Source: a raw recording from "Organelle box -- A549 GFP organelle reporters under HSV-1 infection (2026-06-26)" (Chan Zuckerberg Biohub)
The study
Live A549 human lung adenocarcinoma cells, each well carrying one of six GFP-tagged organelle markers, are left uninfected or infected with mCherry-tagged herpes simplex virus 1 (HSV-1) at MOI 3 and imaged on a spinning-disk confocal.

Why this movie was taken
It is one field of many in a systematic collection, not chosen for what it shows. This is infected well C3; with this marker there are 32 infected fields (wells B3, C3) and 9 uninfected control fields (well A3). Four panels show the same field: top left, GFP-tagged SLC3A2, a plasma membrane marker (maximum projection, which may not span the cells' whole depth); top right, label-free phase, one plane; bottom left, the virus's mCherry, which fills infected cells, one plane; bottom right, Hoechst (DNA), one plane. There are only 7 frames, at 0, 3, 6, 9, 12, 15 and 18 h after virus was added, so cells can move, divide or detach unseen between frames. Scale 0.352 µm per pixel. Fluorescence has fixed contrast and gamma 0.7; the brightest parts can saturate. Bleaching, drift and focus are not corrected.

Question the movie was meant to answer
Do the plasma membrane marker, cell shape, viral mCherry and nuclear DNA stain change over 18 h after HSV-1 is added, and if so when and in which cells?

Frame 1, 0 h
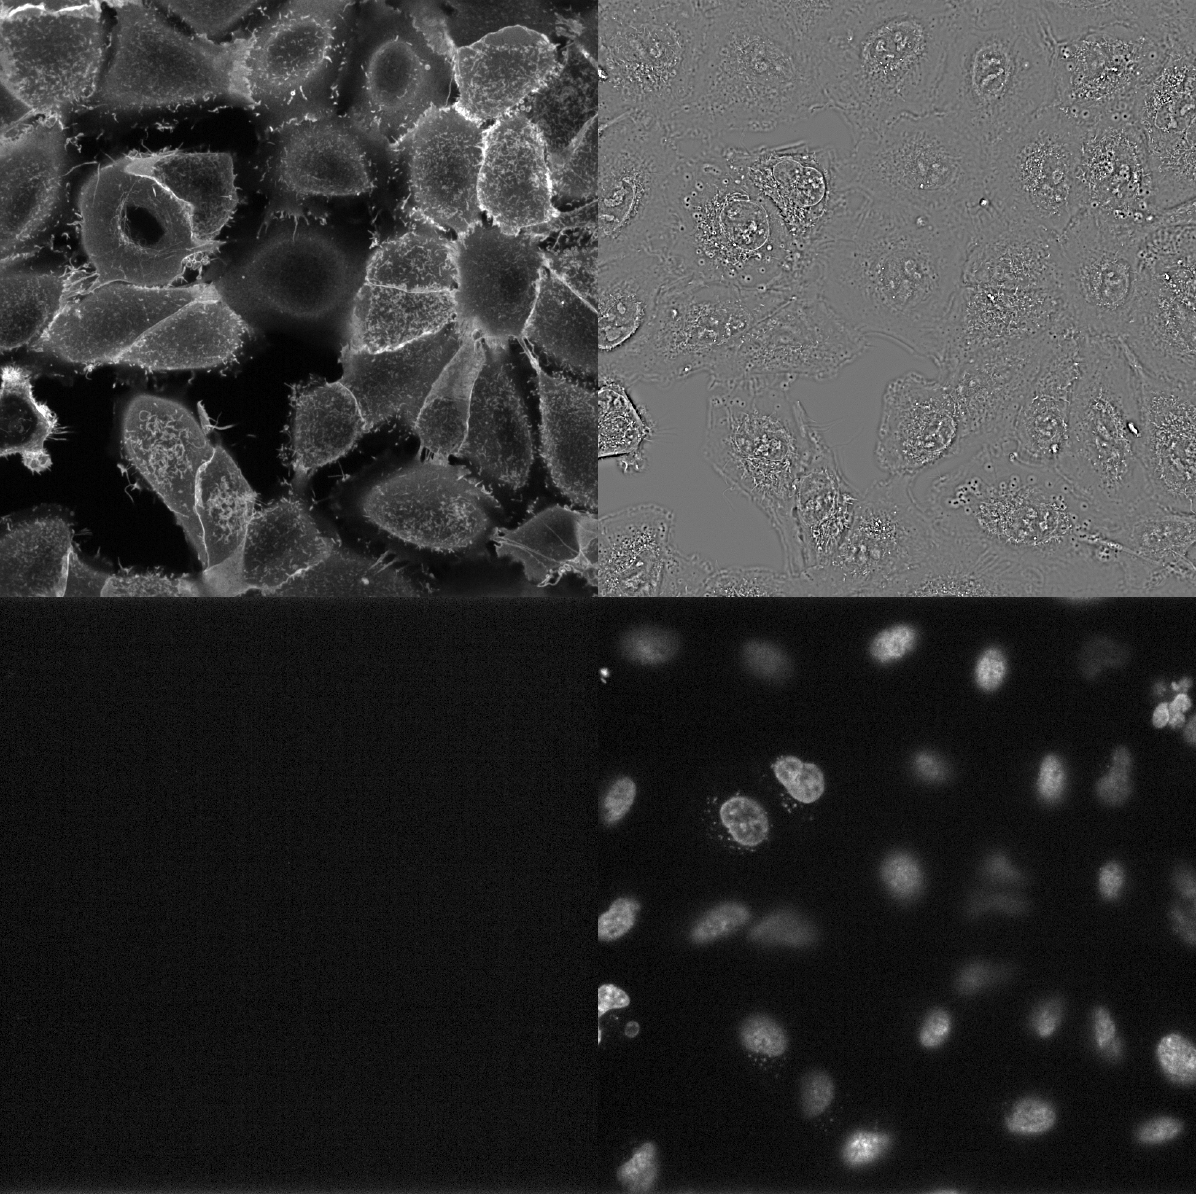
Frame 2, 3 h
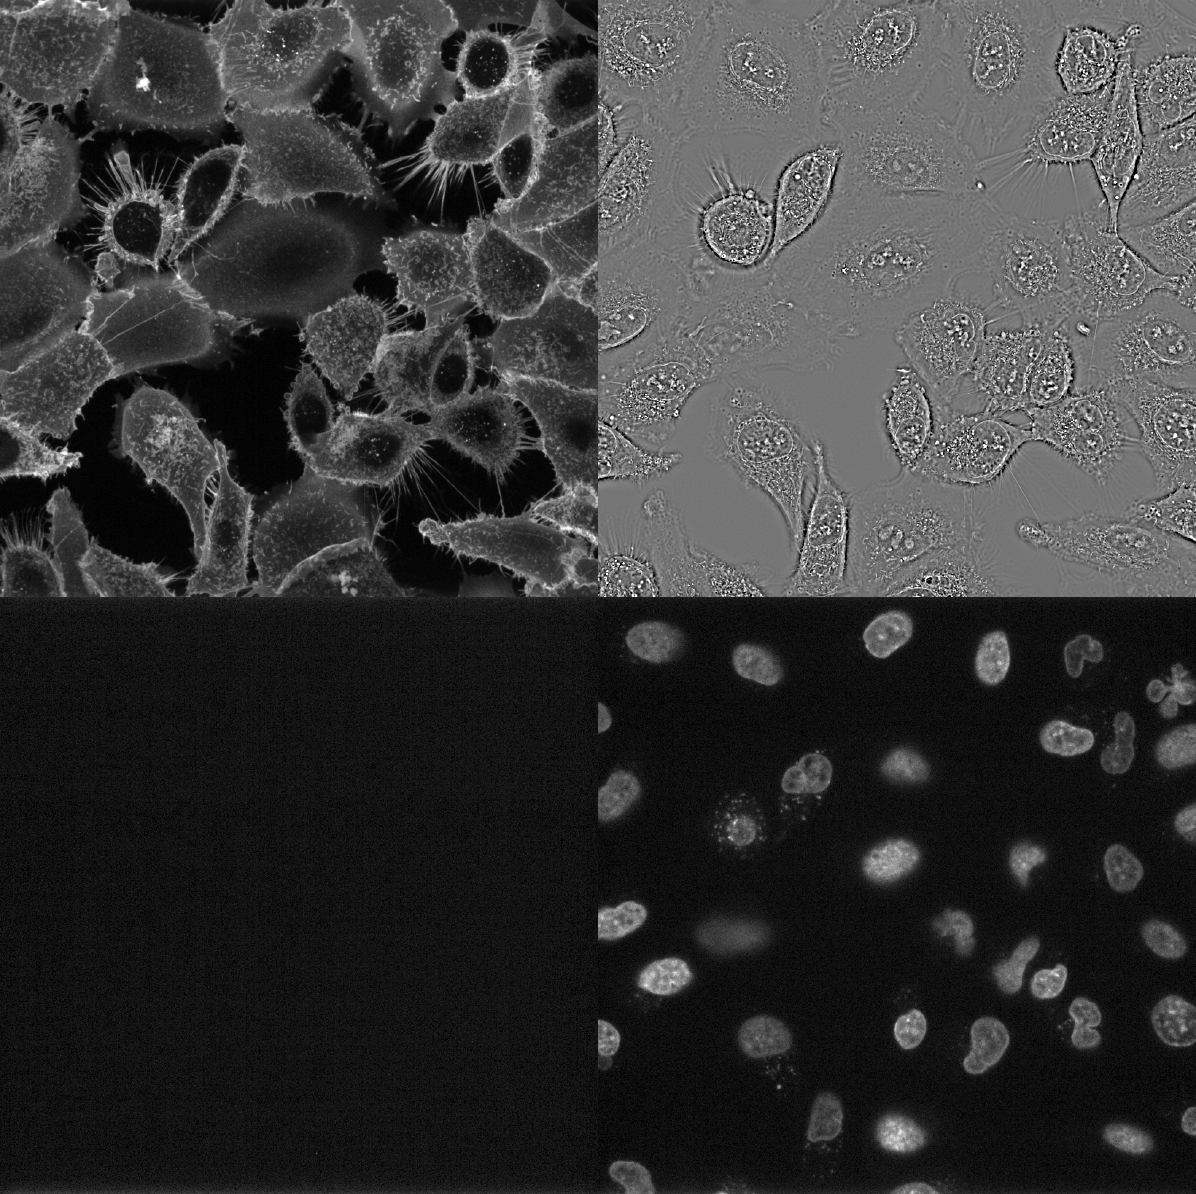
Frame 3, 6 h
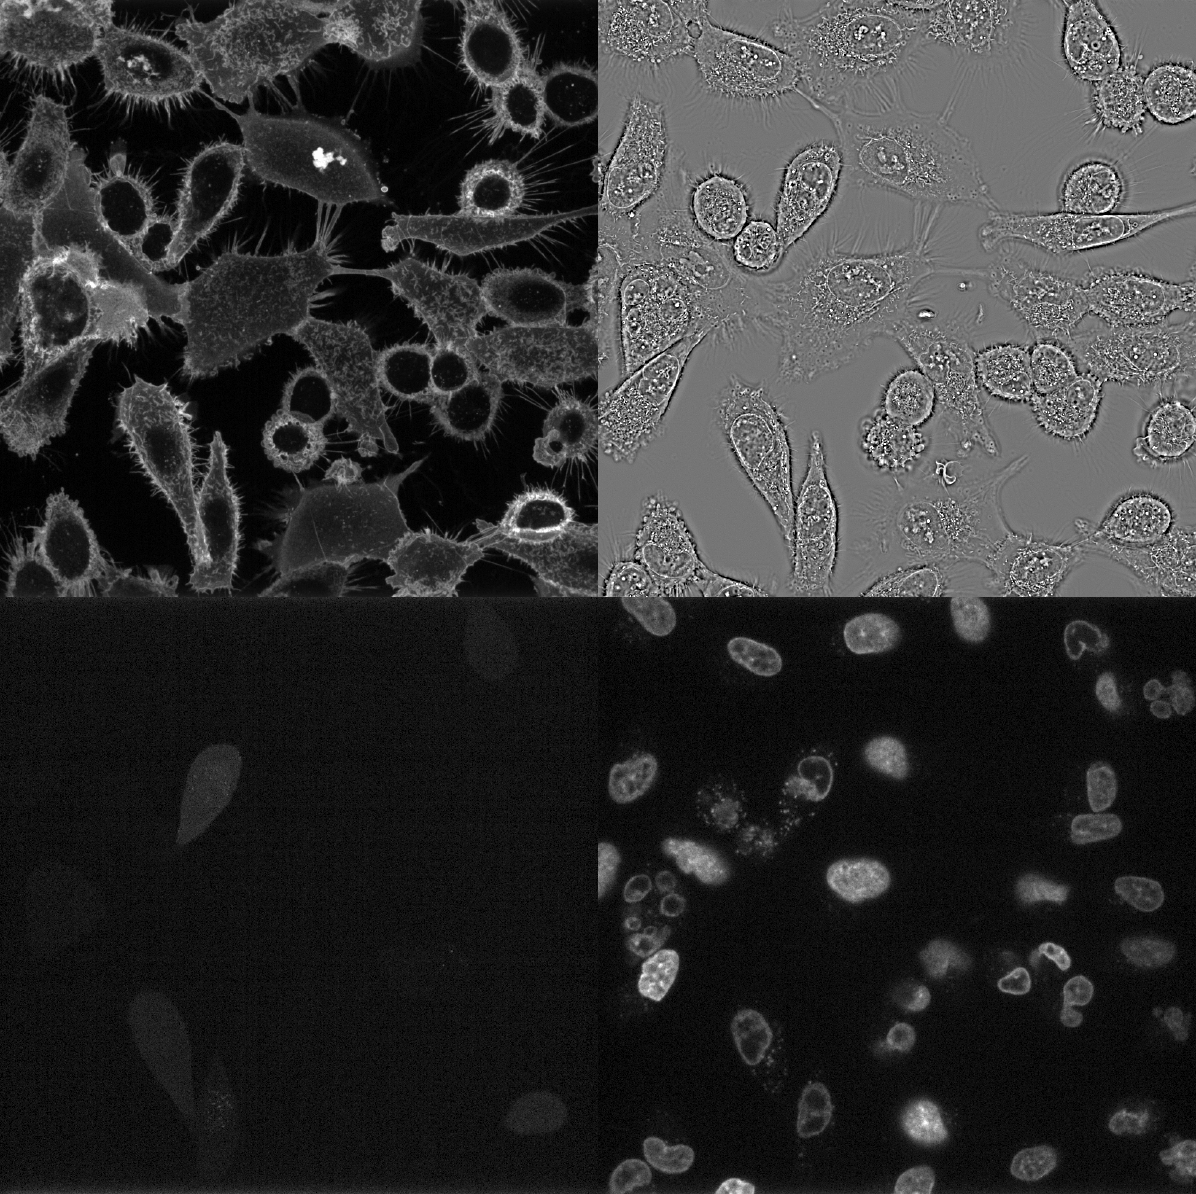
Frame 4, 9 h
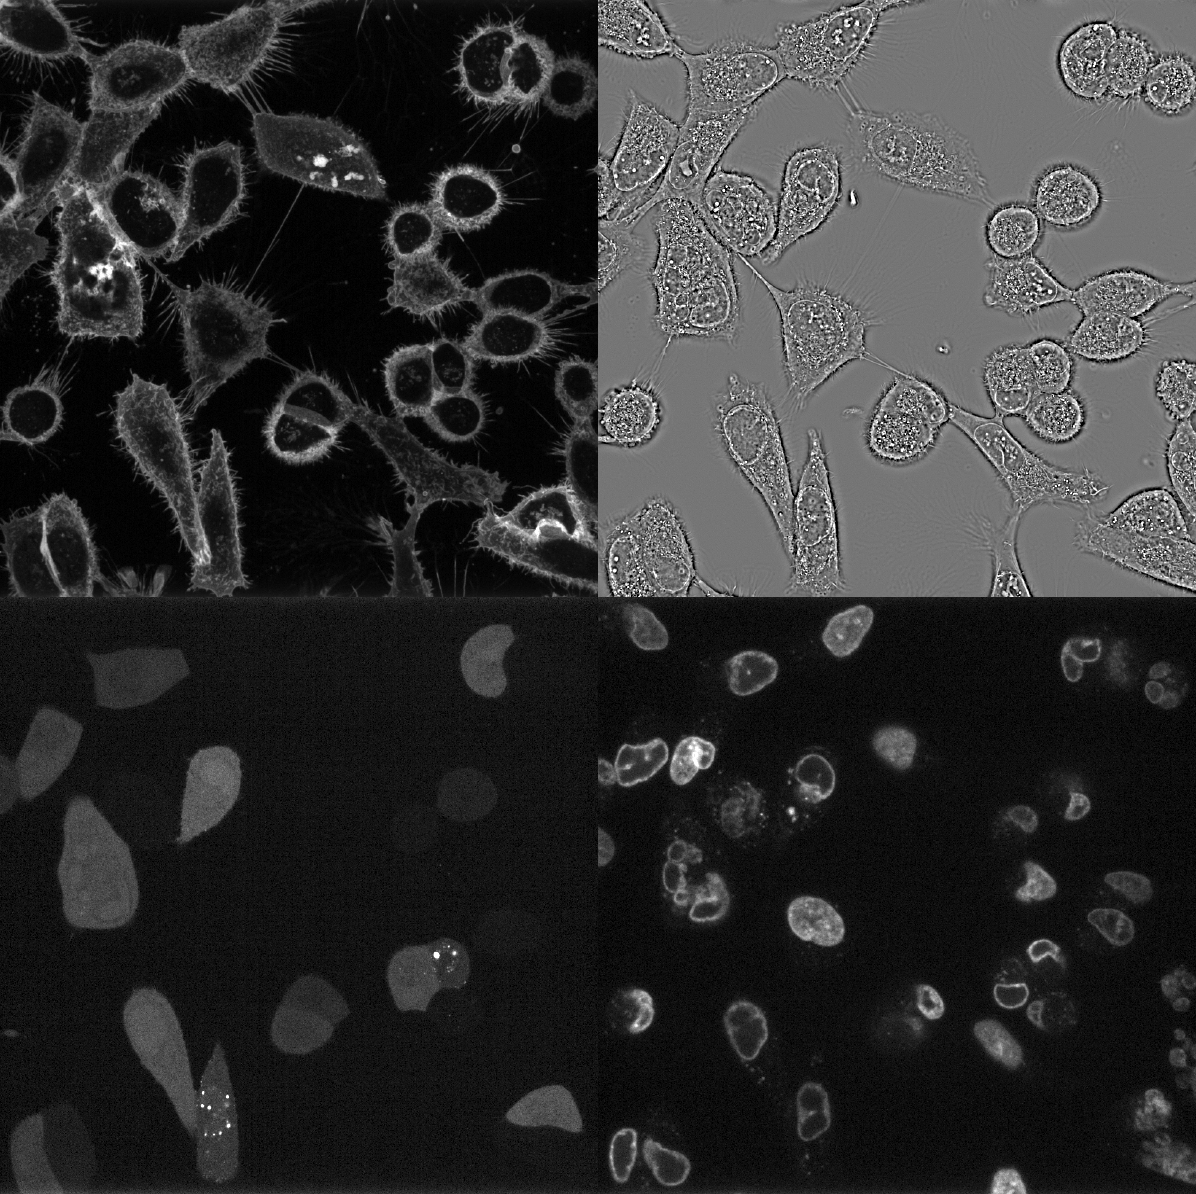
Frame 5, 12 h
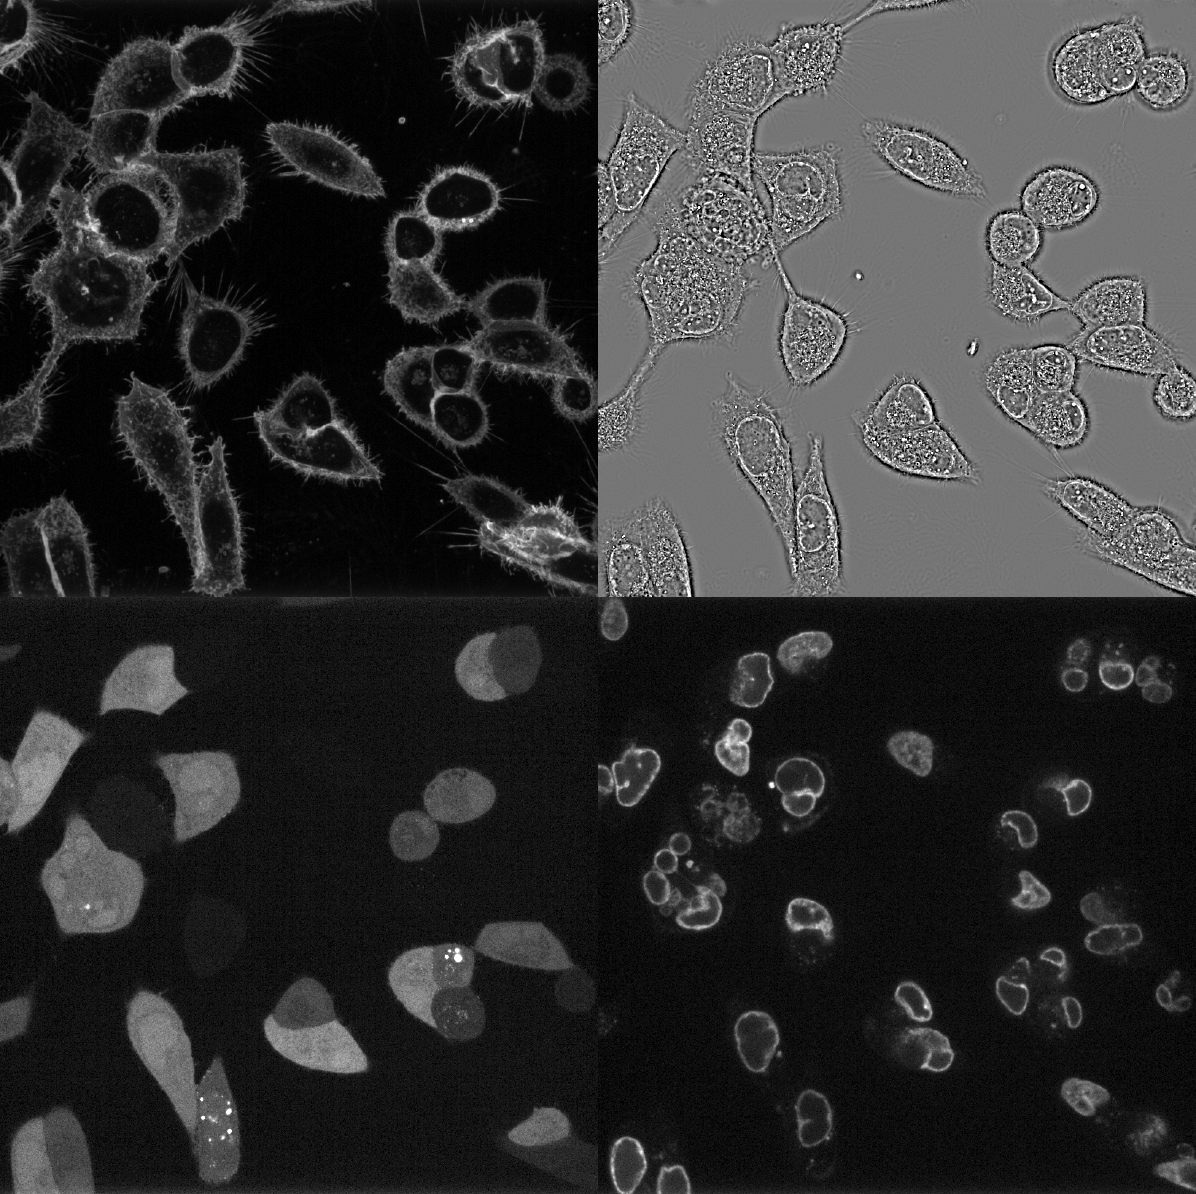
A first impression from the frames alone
Retraction and rounding before any detectable viral reporter. In the frames, cells pull in their edges and leave SLC3A2-positive retraction fibres at 3 h, while the mCherry panel is empty. The central cell contracts while mCherry-dark and its nucleus is still filled, and only later changes chromatin and reporter. The notes say other infected fields do the same and three uninfected fields keep spreading. Inference: a trigger from entry, tegument or immediate-early proteins, or a factor in the inoculum. The reporter may simply lag early gene expression.

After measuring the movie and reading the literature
Cells retract hours before the viral reporter lights
Three hours after herpes simplex virus was added, 49 of 73 lung cancer cell nuclei in three infected fields sat in thickened cells, against 6 of 65 in three uninfected fields, although the virus's red reporter was still undetectable in all of them; what triggers the change was not tested.

The cause is untested. No movie here has a mock inoculum, inactivated virus or an immediate-early reporter. What can be tested is order, and it holds.

A549 cells lie flat at 0 h. By 3 h many have thickened, drawn in their edges and left SLC3A2-positive retraction fibres, while the boosted virus channel is empty. Across three infected fields, 49 of 73 nuclei sit in thick cells at 3 h and none has detectable mCherry; at 6 h it is 69 of 75, 42 of them dark. Three uninfected fields give 6 of 65 and 8 of 72. The change at 3 h is moderate: a stricter cut-off gives 16 of 73 against 3 of 65, and covered area has dropped by only 0.03-0.07. By 9 h it has fallen in all three infected fields and risen in all three controls.

Of 68 nuclei followed from 0 h, 17 thickened before the reporter, 4 in the same frame, 9 were already thick, none lit first, and 38 were lost. At the stricter cut-off some flat nuclei were positive, so "always first" depends on definition.

The named cells fit. The upper-left cell shrinks from about 1,320 to 400 µm2 by 3 h and is clearly positive only at 9 h. The central cell shrinks from about 3,410 to 2,030 µm2 between 6 and 9 h below threshold with a filled nucleus; at 12 h mCherry is clear and DNA rim-like.

Projection could distort the GFP outlines at 0-3 h, but single-plane phase shows the same change and controls do not.

Every tested nucleus was positive at 15 h (67 of 67), so dark retracting cells were probably infected. Whether early thickening predicts earlier reporter is undecided: a pooled correlation weakened within fields (p=0.063 and 0.15). Infected fields were also thicker at 0 h, with only one control well and no stated mock. An inoculum effect therefore stays open at about 20%.

The nearest paper, PMC7948757, puts HSV-1 rounding in fibroblasts after ICP0 is made and as gC-mCherry appears. PMC6249643 reports HeLa cytopathic effect from 8-10 h without sampling 3 h. HSV-1 rounding is known; left as new is its timing in these A549 fields, in a limited open-access search. The most likely reading, about 65% and inferred, is early cytopathic effect with a lagging reporter.

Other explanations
1. Soluble factor in the inoculum, or medium handling: about 20%. For: nearly all cells change (69 of 75 thick at 6 h, 42 of them dark); 0-h difference; no record that A3 received a mock inoculum; only one control well. Against: progressive to 9-12 h without recovery by 18 h.
2. Entry, tegument or receptor signalling without new viral gene expression: about 13%. For: onset by 3 h while dark; HSV binding can activate Cdc42/RhoA (review PMC5850386). Against: slow and progressive; no inactivated-virus test.
3. Focus, projection or display artefact: about 2%. GFP is a maximum projection and floods in flat cells at 0-3 h, and Hoechst is blurred there. But single-plane phase shows the same rounding, controls shown the same way spread, and covered area falls while phase contrast rises, the opposite of losing dim edges by defocus.
4. Mitotic rounding: under 1% as the main cause; isolated control cells with condensed chromosomes show what it looks like.

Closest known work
NEAREST: PMC7948757 (opened, passages): eYFP-ICP0/gC-mCherry HSV-1 in HFF fibroblasts at 3.5-9.5 h; cells start to round at stage 3, after ICP0 has moved to the cytoplasm and as gC-mCherry appears. Same: HSV-1 rounding set on a reporter clock. Differs: fibroblasts, a gC fusion, rounding at rather than ahead of mCherry, no cell-area measurement seen in the passages. What is left as new: only the timing in A549 cells with this reporter.
PMC6249643 (opened, passages): label-free HSV-1-GFP (CMV promoter, MOI 10) in HeLa, CPE from 8-10 h. Differs: sampled at 0 then 8 h onward, so 3 h was not seen.
PMC5215335 (opened, passages): pUL7-pUL51 stabilises focal adhesions; deletion mutants round faster than wild type. Differs: mutant comparison in fixed cells, 16 h in the passage read.
PMC5850386 (opened, passages): review of alphaherpesvirus actin remodelling, Cdc42/RhoA activation on binding, US3 stress-fibre loss. Differs: no order against a reporter.
PMC10385634 (opened, passages): ICP4-associated Rap1b activation at 6 h with stress fibres and protrusions in corneal cells; differs in not describing rounding in the passages.
PMC2882321 (opened, only a reference-list hit): ICP0 dismantles microtubules, by its title.

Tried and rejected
GFP threshold coverage flooded in flat, hazy cells; replaced by phase coverage. A fixed mCherry cut-off of 23 called control and edge nuclei positive because the panel is brighter at its edges; replaced by a control-derived background, checked by holding out each control in turn. Central-cell area at 0 and 3 h rejected because the outline leaked. Rounded bystanders that never become infected: none found, 0 of 67 nuclei negative at 15 h and 0 of 62 at 18 h; nuclei near panel edges, missed or lost nuclei are excluded. Cell-by-cell link: pooled correlation was significant but did not survive within-field permutation (p=0.063 and 0.15), and an earlier pooled result (45 cells, rho 0.33 and 0.40) used uncorrected mCherry, so no such link is claimed. The 3-h mCherry difference was not taken as expression because a similar offset exists at 0 h.

